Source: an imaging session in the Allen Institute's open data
# Deep interneurons tell a grating from its upside-down twin, while flashes suppress many shallow ones

Turn a striped pattern upside down and its orientation stays the same. Only the positions of the light and dark bars can change. Inhibitory neurons in mouse visual cortex are known for broad tuning, so they might be expected to overlook this. In the mouse described here, the deeper inhibitory cells told one such pair of gratings apart as well as they told gratings at right angles. Some were excited by one and suppressed by the other.

About 200 µm above them, inhibition behaved differently. Many cells near the surface were pushed down by each flash, seemed to climb during long waits for water, and surged the one time the flashes ended. Cells at every depth signalled a change of grating within about a tenth of a second, usually even when the mouse failed to respond.

## The circuit and the task

Inhibitory neurons control when and where the excitatory cells of the cortex can fire. From other work, parvalbumin (PV) cells inhibit cell bodies, somatostatin (SST) cells inhibit dendrites, and VIP cells mainly inhibit other inhibitory cells. Layer 1, at the surface, has its own types, which act on the tips of dendrites. The mixture changes with depth, and the types respond differently to arousal (Bugeon et al., 2022, Nature).

This 16-week-old male mouse carried the calcium indicator jGCaMP8s in all these classes at once, so cell types named below are guesses. The Allen Institute imaged eight stacked planes of primary visual cortex, each 400 µm wide, about 11 times a second for an hour. They held 512 cells. I call the 200 cells at 36–120 µm "upper" (roughly layer 1 and the top of layer 2) and the 204 at 242–296 µm "deep" (lower layer 2/3). Activity is given as a percentage of baseline fluorescence.

The mouse was at an early stage of learning to detect changes. A grating flashed for a quarter of a second every three quarters of a second, with grey in between. Licking when it turned by a right angle earned water, and licking too soon postponed the change. There were 4,800 flashes and 135 changes.

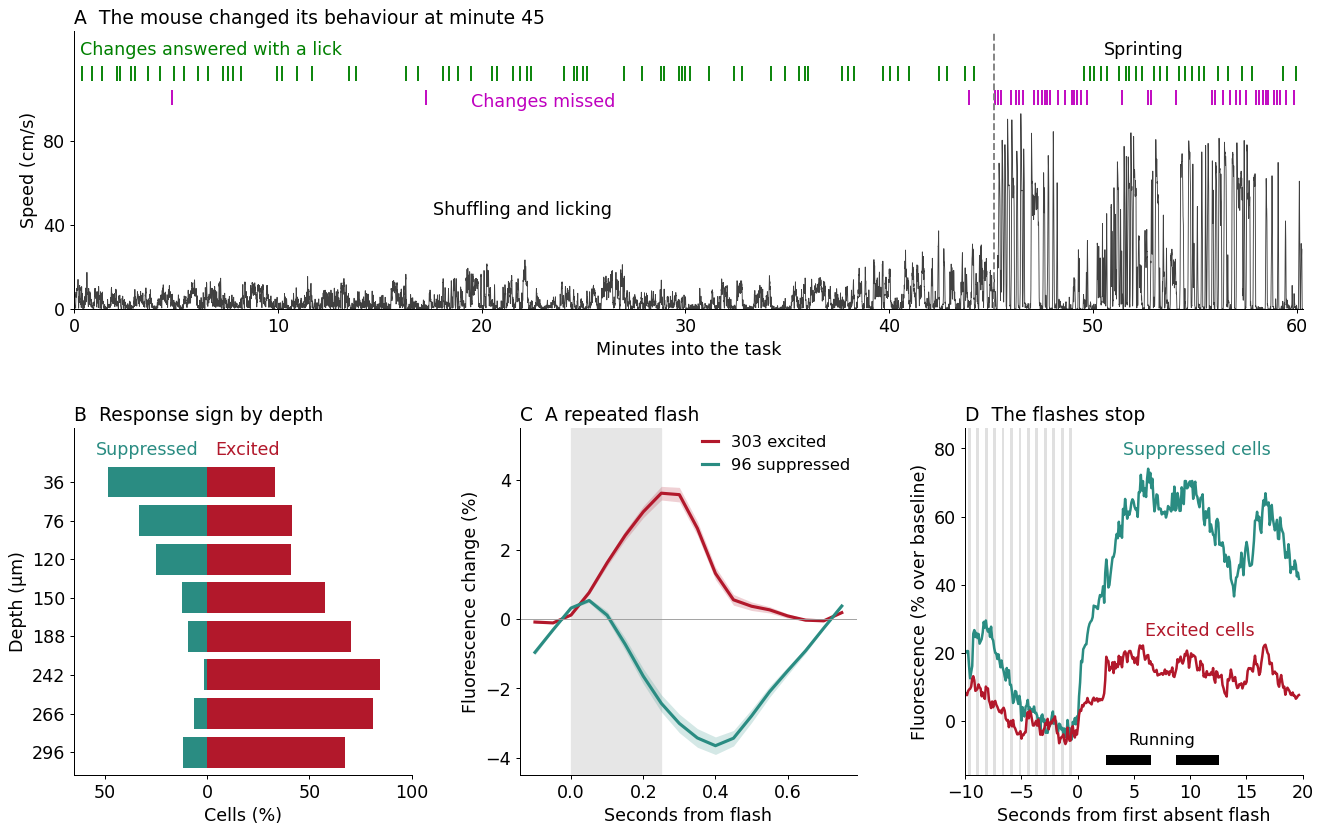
For 45 minutes the mouse was accurate but impatient (panel A). It shuffled on its wheel and answered 67 of 70 changes, but it also licked at 40% of comparable unchanged flashes. Its guesses kept time with the screen: 82% of licking bouts began 0.25–0.5 s after a flash began. Then it abruptly began alternating between rest and sprints of about 60 cm/s. In the last 15 minutes it answered only 24 of 65 changes and licked at 10% of unchanged flashes. Most misses came between sprints.

## 1. The same flash excites deep cells and suppresses many shallow ones

Repeated flashes reliably excited 303 cells and suppressed 96, with median responses of +2.5% and −1.6%. Depth strongly predicted the sign (panel B). At 36 µm, 29 of 60 cells were suppressed and 20 were excited. At 242 µm, 54 of 64 were excited and just one was suppressed. Excited cells peaked as the flash ended. Suppressed cells reached their low point at 0.4 s, then climbed through the grey interval until the next flash cut them off (panel C).

Each cell's response was stable, correlating at 0.92 between the two halves of the session. The pattern also held when the mouse neither moved nor licked. Movement nearly tripled the response of excited cells, from 1.6% to 4.4%, but barely altered the suppression. Correcting for the glow of surrounding fibres deepens the dip but does not create it. In uncorrected fluorescence, 51 of the 96 cells had fallen by the end of the flash and 91 by 0.4 s.

The probable mechanism is inhibition of inhibition. Large gratings strongly drive SST cells, which inhibit VIP cells, and high contrast suppresses VIP cells (Millman et al., 2020, eLife). In trained mice, VIP cells ramp up between familiar natural images and fall when each appears (Garrett et al., 2020, eLife). This session shows a similar rhythm already present at the grating stage of training, and commonest in layer 1, where many cells are probably not VIP cells.

## 2. When the flashes stopped, the suppressed cells surged

The task ended with 20 seconds of blank screen (panel D). Within about two seconds of the first absent flash, the suppressed cells rose from −2% to 32%, while the mouse was still motionless. That rise was twice the largest in 245 comparable still stretches of the task. The mouse then ran, and these cells averaged 56% over the blank period, against 21% during the task. The excited cells went only from 9% to 14%.

The small dip after each flash may therefore understate a much larger, continuous restraint by the train of flashes. But this happened once, and surprise could have contributed. In the 20 blank seconds before the task, the suppressed cells were no more active than movement predicted. What both blank periods shared was an ordering: the more a flash suppressed a cell, the more the blank screen favoured it (correlations with the flash response of −0.2 to −0.36 before the task, depending on the baseline, and −0.41 after).

Cells also kept many of their partners without a stimulus. The pattern of which pairs fluctuated together on the blank screen correlated at 0.51 with the pattern during the task, compared with 0.63–0.75 for equally short samples of the task itself. Much of this coordination probably comes from shared non-visual inputs, including those that signal movement.

## 3. Deep cells distinguish two gratings of the same orientation

The four gratings formed two pairs of twins, each twin being the other turned through 180°. By the usual convention, 0° and 180° are vertical, and 90° and 270° are horizontal. Changes never went from one twin to the other, so the mouse had no need to tell them apart.

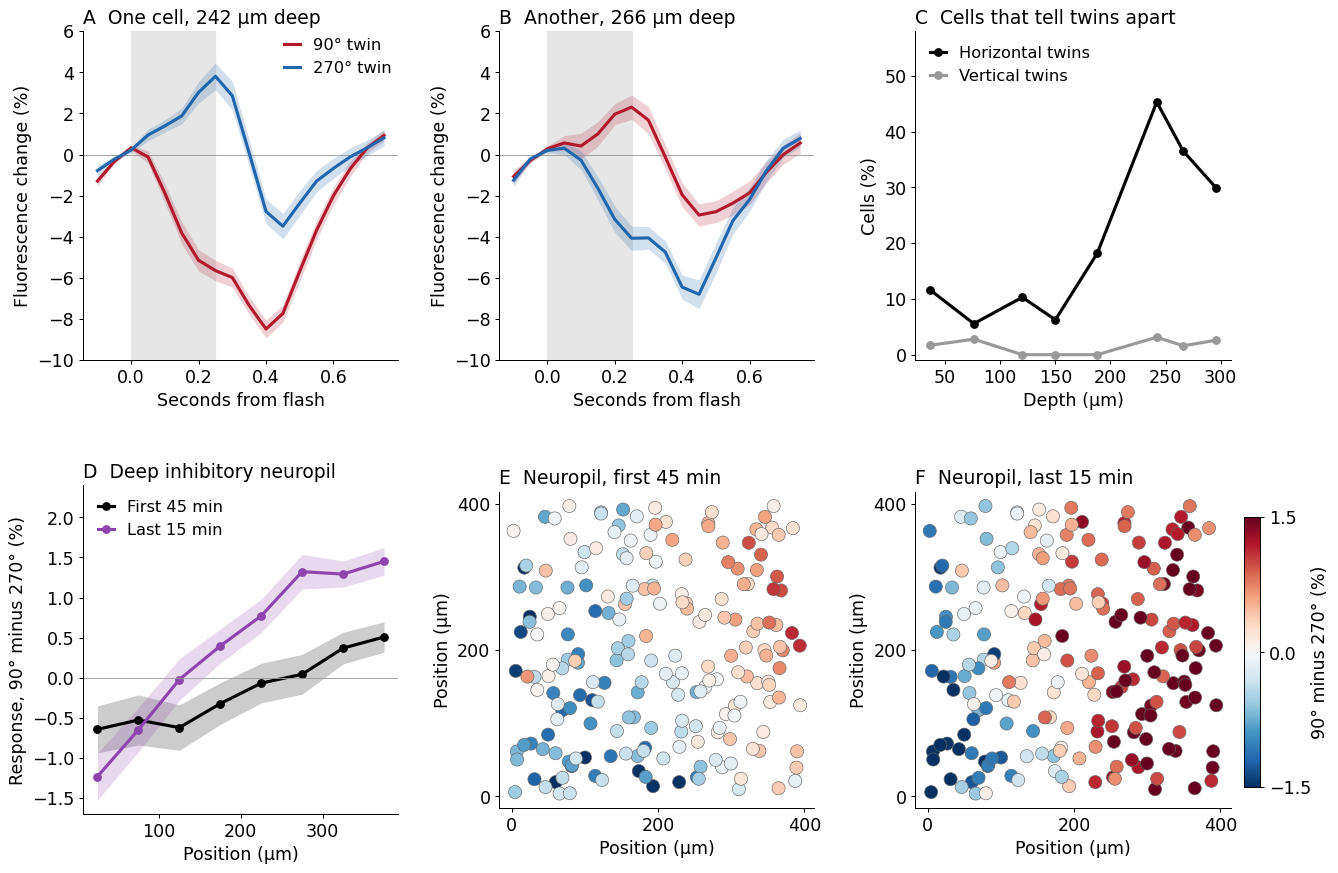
Yet 105 cells responded differently to the two horizontal twins, almost as many as the 111 that distinguished horizontal from vertical. They made up 37% of deep cells and only 9% of upper cells (panel C). Sixteen cells, 15 of them deep, reversed sign, rising during one twin and falling during the other. Panels A and B show two clear examples with opposite preferences.

From the population's response to a single flash, a simple readout named the horizontal twin correctly on 94% of flashes it had not been trained on. Shuffled labels gave 53%, and pairs of gratings at right angles gave 88–92%. Two hundred deep cells were enough for 94%, whereas 200 upper cells reached 73%, about what they scored for right angles. The vertical twins were much harder: only eight cells' flash responses separated them, and the readout managed 67%.

Upper cells were not blind to the difference, however. Their sustained fluorescence, which accumulates over several flashes, named the horizontal twin 94% of the time, against 99% for deep cells. The same measure in the whole population separated even the vertical twins on 82% of flashes.

A trace of screen light reached the microscope, and it differed between twins. The images themselves were unavailable, so this is the best evidence that their bars fell in different places, but it cannot explain the result. The leak was equally large for both pairs, and frames taken just outside the flash still gave 90% for the horizontal twins and 62% for the vertical ones. The difference also persisted while the mouse stood still.

The likely explanation is that these cells care whether a light or a dark bar covers their patch of visual space. The bars in the published protocol are wide, about 12.5°, and mouse visual cortex contains local domains that favour light or dark (Tring et al., 2022, Nature Communications). PV cells are broadly tuned to orientation but draw strong input from neighbours with similar responses (Znamenskiy et al., 2024, Neuron). Pooling such neighbours could blur orientation while preserving position and brightness. My guess for the weaker vertical result is that sideways eye movements shift vertical bars across the retina while leaving horizontal bars in place. No eye measurements were available to test this.

## 4. A coarse map of the preference sharpens during the hour

The neuropil, the mesh of inhibitory axons and dendrites between the cell bodies, showed the same distinction laid out in space (panels D–F; each dot in the maps is the neuropil around one deep cell). One side of the field preferred the 270° twin and the other the 90° twin. Preference correlated with position at 0.56–0.88 in each of the three deep planes. The map faded towards the surface. It was still present at 120 µm (0.60), though about a fifth as steep, and nearly absent in the two shallowest planes.

Cell bodies followed the map loosely. Among selective deep cells, 21 of 26 in the third of the field at one edge preferred 90°, against 10 of 26 at the opposite edge. That order came mostly from the plane at 242 µm; further down, a cell's position said almost nothing about its preference. Deep inhibition therefore seems to carry a coarse imprint of the stripes, with individual cells scattered widely around it.

The map was faint at first and more than twice as steep in the last 15 minutes as in the first 45. Its border also appears to move, but that shift was within the noise. Single cells were somewhat less faithful to a twin than to an orientation. Of cells selective in the first half hour, 112 of 116 kept their preferred orientation in the second, and 72 of 90 kept their preferred twin.

A readout of twin responses trained on the first quarter of the session scored 96% and 92% in the next two quarters, then 72% in the last, when behaviour had changed. Readouts for gratings at right angles slipped too, to 71–76%. With examples from the whole session the twin readout recovered to 89%, so the information had largely been rearranged. The rearrangement was partial, because the cells' sustained fluorescence still identified the twins late on. A shift in resting gaze or arousal could produce such drift without any synapse changing, and I think that more likely than learning.

## 5. The change signal follows the screen, whether or not the mouse licks

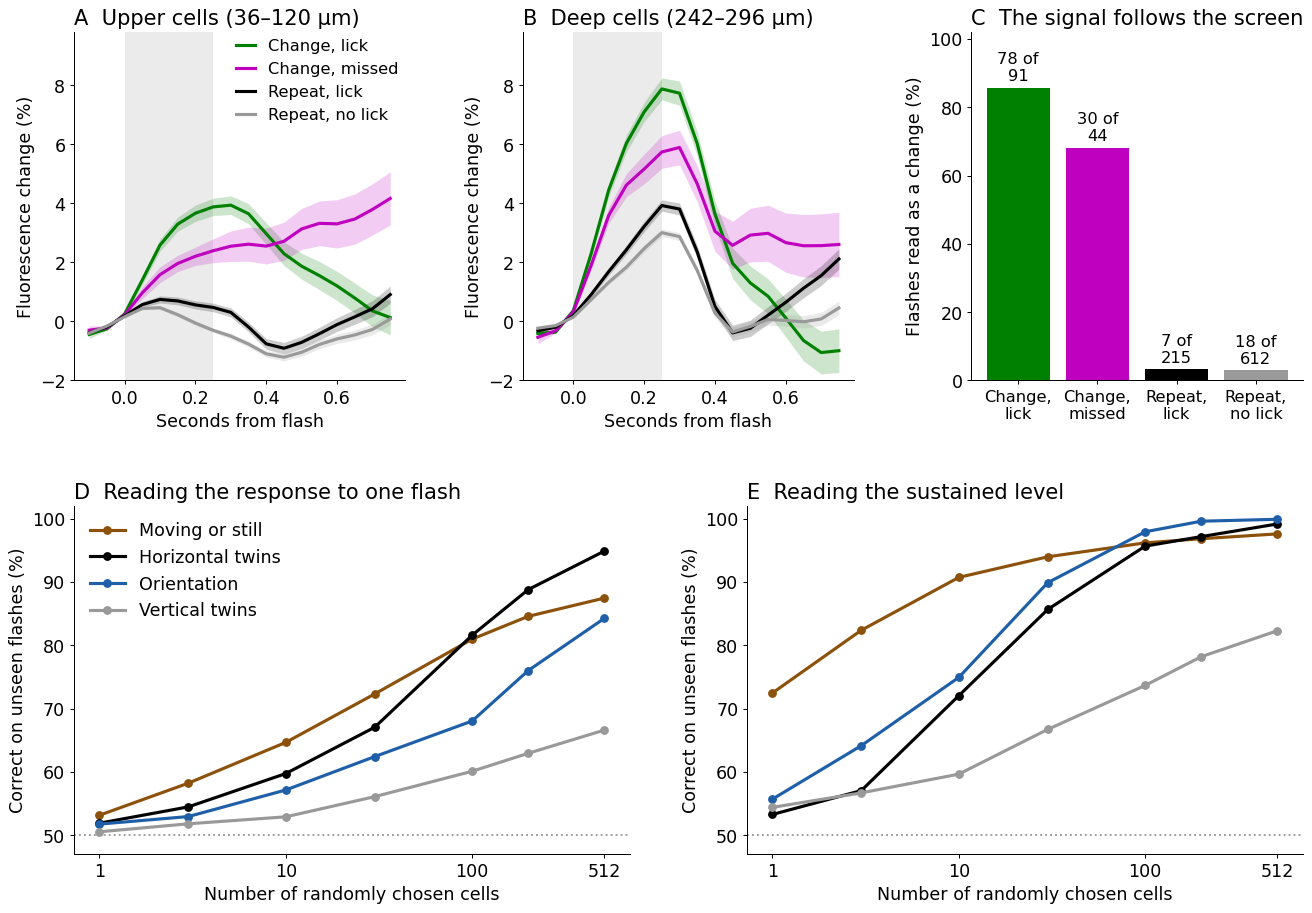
A new orientation raised the early response, measured 0.1–0.2 s into the flash, from 2.0% to 5.4% in deep cells and from 0.3% to 2.8% in upper cells (panels A and B). In all, 158 cells responded reliably more to a change, and none responded reliably less. The suppressed cells, on average, lost their usual dip. The extra activity began within about 0.1 s at both depths, well ahead of the typical lick at 0.36 s. Two flashes later the response was back to normal.

This signal did not settle what the mouse did (panel C). The population marked 78 of 91 answered changes as changes, and also 30 of the 44 that the mouse missed. It marked only 3% of unchanged flashes, whether or not the mouse licked at them. The mouse's many false alarms therefore show no sign of being changes falsely seen by these cells. In the first 45 minutes, when most of those licks occurred, early activity barely predicted them, scoring 0.54 where 0.5 is chance and 1 is perfect.

Answered changes do look larger than missed ones in the figure, but nearly all the misses came late. The population's change response fell from 4.6% in the first 45 minutes to about 3% afterwards. Within that last period, answered and missed changes gave almost identical responses, 2.9% and 3.0%. Movement did matter: changes evoked 4.9% when the mouse was moving and 3.0% when it was still.

The simplest mechanism is adaptation. Repetition weakens the inputs carrying one orientation, and a change recruits rested ones. In keeping with this, changes that followed longer runs of repeats evoked somewhat larger responses (rank correlation 0.27). The mouse's errors probably arose elsewhere, although the unrecorded excitatory cells could tell a different story.

## 6. A few slow steps recruit nearly the whole population

Movement was so widely signalled that a handful of cells revealed it (panels D and E above). The sustained fluorescence of one randomly chosen cell told clear movement from stillness 72% of the time, and ten cells reached 91%. For orientation, the same measure gave 56% and 75%. The grating caught up as cells were added: 100 cells gave 98% for orientation and 96% for movement. The brief response to one flash revealed less, giving 84% and 87% from all 512 cells.

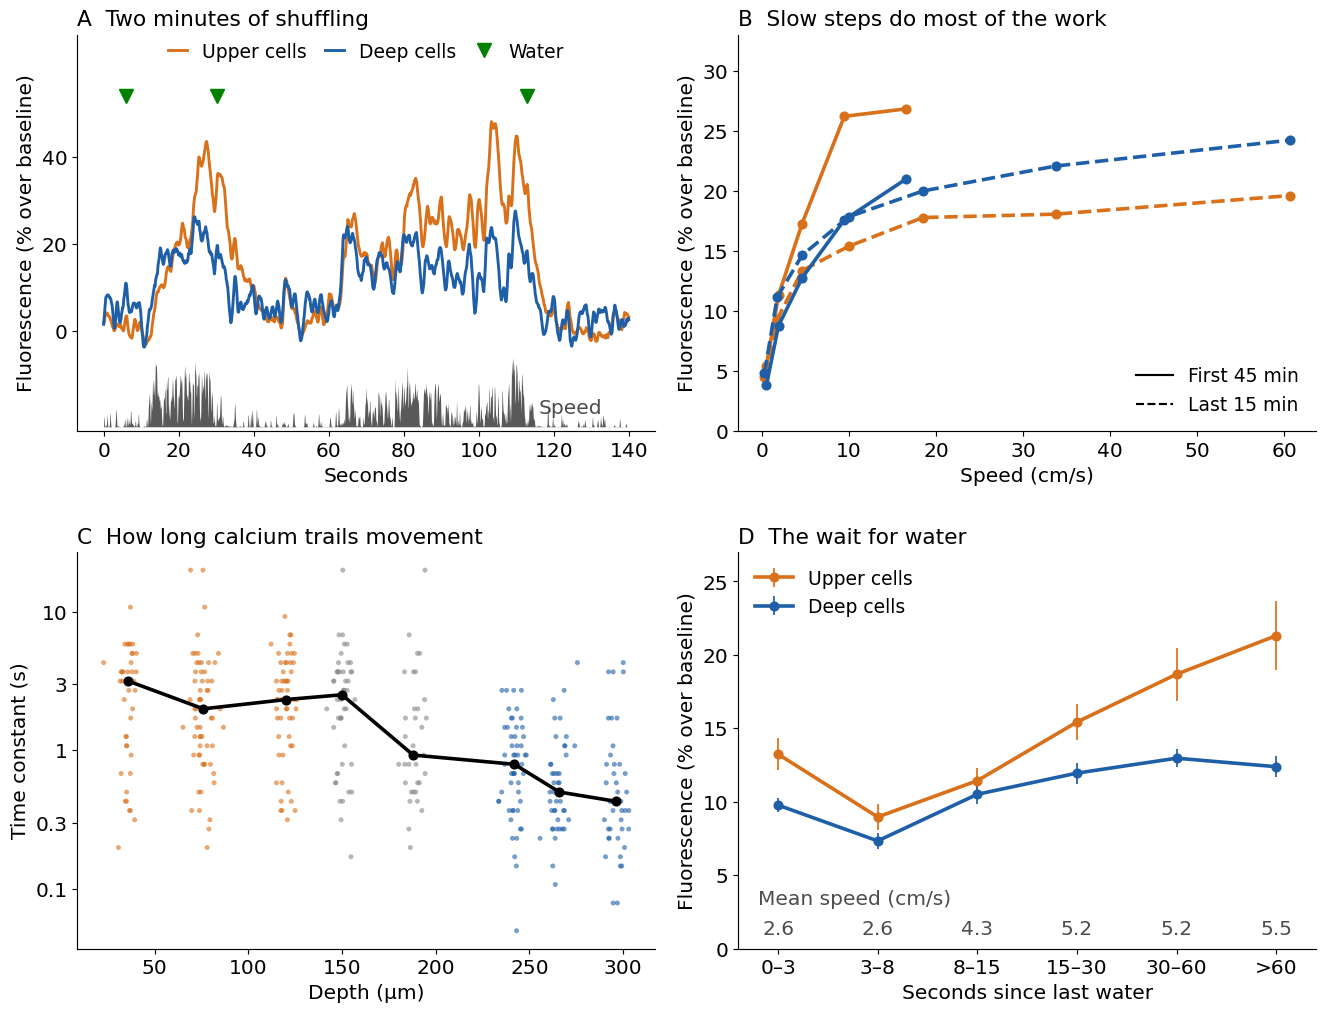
Activity rose with movement in 453 cells and fell in only six, an imbalance that cells slipping in and out of focus would be unlikely to produce. Most of the effect came at low speed (panel B). In the last 15 minutes, mean activity was 4% at rest, 17% at about 10 cm/s and 20% at 63 cm/s. Running six times faster added little.

Locomotion is known to recruit PV, SST and VIP cells together during visual stimulation (Pakan et al., 2016, eLife). Acetylcholine-releasing axons in visual cortex carry a nearly on-or-off signal of locomotion (Yogesh and Keller, 2024, eLife), which makes them a plausible source of this saturation.

The pace varied with depth (panels A and C). During the first 45 minutes, calcium trailed movement with a median time constant of 2.3 s in upper cells and 0.6 s in deep cells. Within the upper planes, suppressed cells were slower than excited ones, at 3.2 s against about 2 s. These cells need not fire for longer, however. Brighter cells were somewhat slower, and the lag vanished in estimates of firing that discount each cell's calcium decay. Cell types may simply clear calcium at different rates.

## 7. Upper cells may climb during a long wait for water

Water was followed by quiet. Three to six seconds after a reward, 262 cells were less active than before it and only one was more active. The mouse slowed down at the same time, and its movement and licking accounted for the fall. Reward is known to excite VIP cells (Szadai et al., 2022, eLife). Here 52 cells rose during drinking, just after the grating changed, but about 100 fell.

What came next was less easily explained by movement (panel D). Because the mouse kept postponing the change by licking, its waits in the first 45 minutes lasted a median of 31 s and up to 148 s. Speed levelled off after about 15 s, and so did the deep cells, at 12–13%. The upper cells kept climbing, from 15% at 15–30 s to 21% beyond a minute. Within individual waits, and allowing for movement and licking, they gained 1.8 percentage points with each doubling of the wait (95% interval, 0.3–3.0). Deep cells gained 0.4. The climb belonged mainly to the upper cells that flashes suppressed, which gained about 3 points, against about 1 for their neighbours.

In the last 15 minutes, when the mouse guessed less and changes came sooner, upper cells reached only about 15% at a walking speed that had earlier produced 26% (panel B). Deep cells gave about 18% in both periods. The upper planes also drifted more in focus, by 6–8 µm against 1.5–3 µm, which could contribute to that difference.

This is the most tentative finding. Only 12 waits exceeded a minute, and direct comparisons of early and late moments in the same wait were mostly not significant. Time without water was also time spent viewing one grating, so the climb could reflect a gradual escape from visual suppression. It could equally reflect mounting arousal, delivered by the long-range inputs that converge on layer 1.

## What this adds up to

In this one mouse, inhibition in the top 300 µm of visual cortex shared two broad signals, one for movement and one for visual change. Beneath those, its content depended on depth. Deep cells followed each flash and retained local detail that the task never asked for. Upper cells showed less of that detail flash by flash, were often held down by the stimulus, and had slower calcium signals. Identifying the cell types and tracking the eyes would show how much of this division belongs to particular classes of neuron, and whether the changing map is simply a shifting gaze.

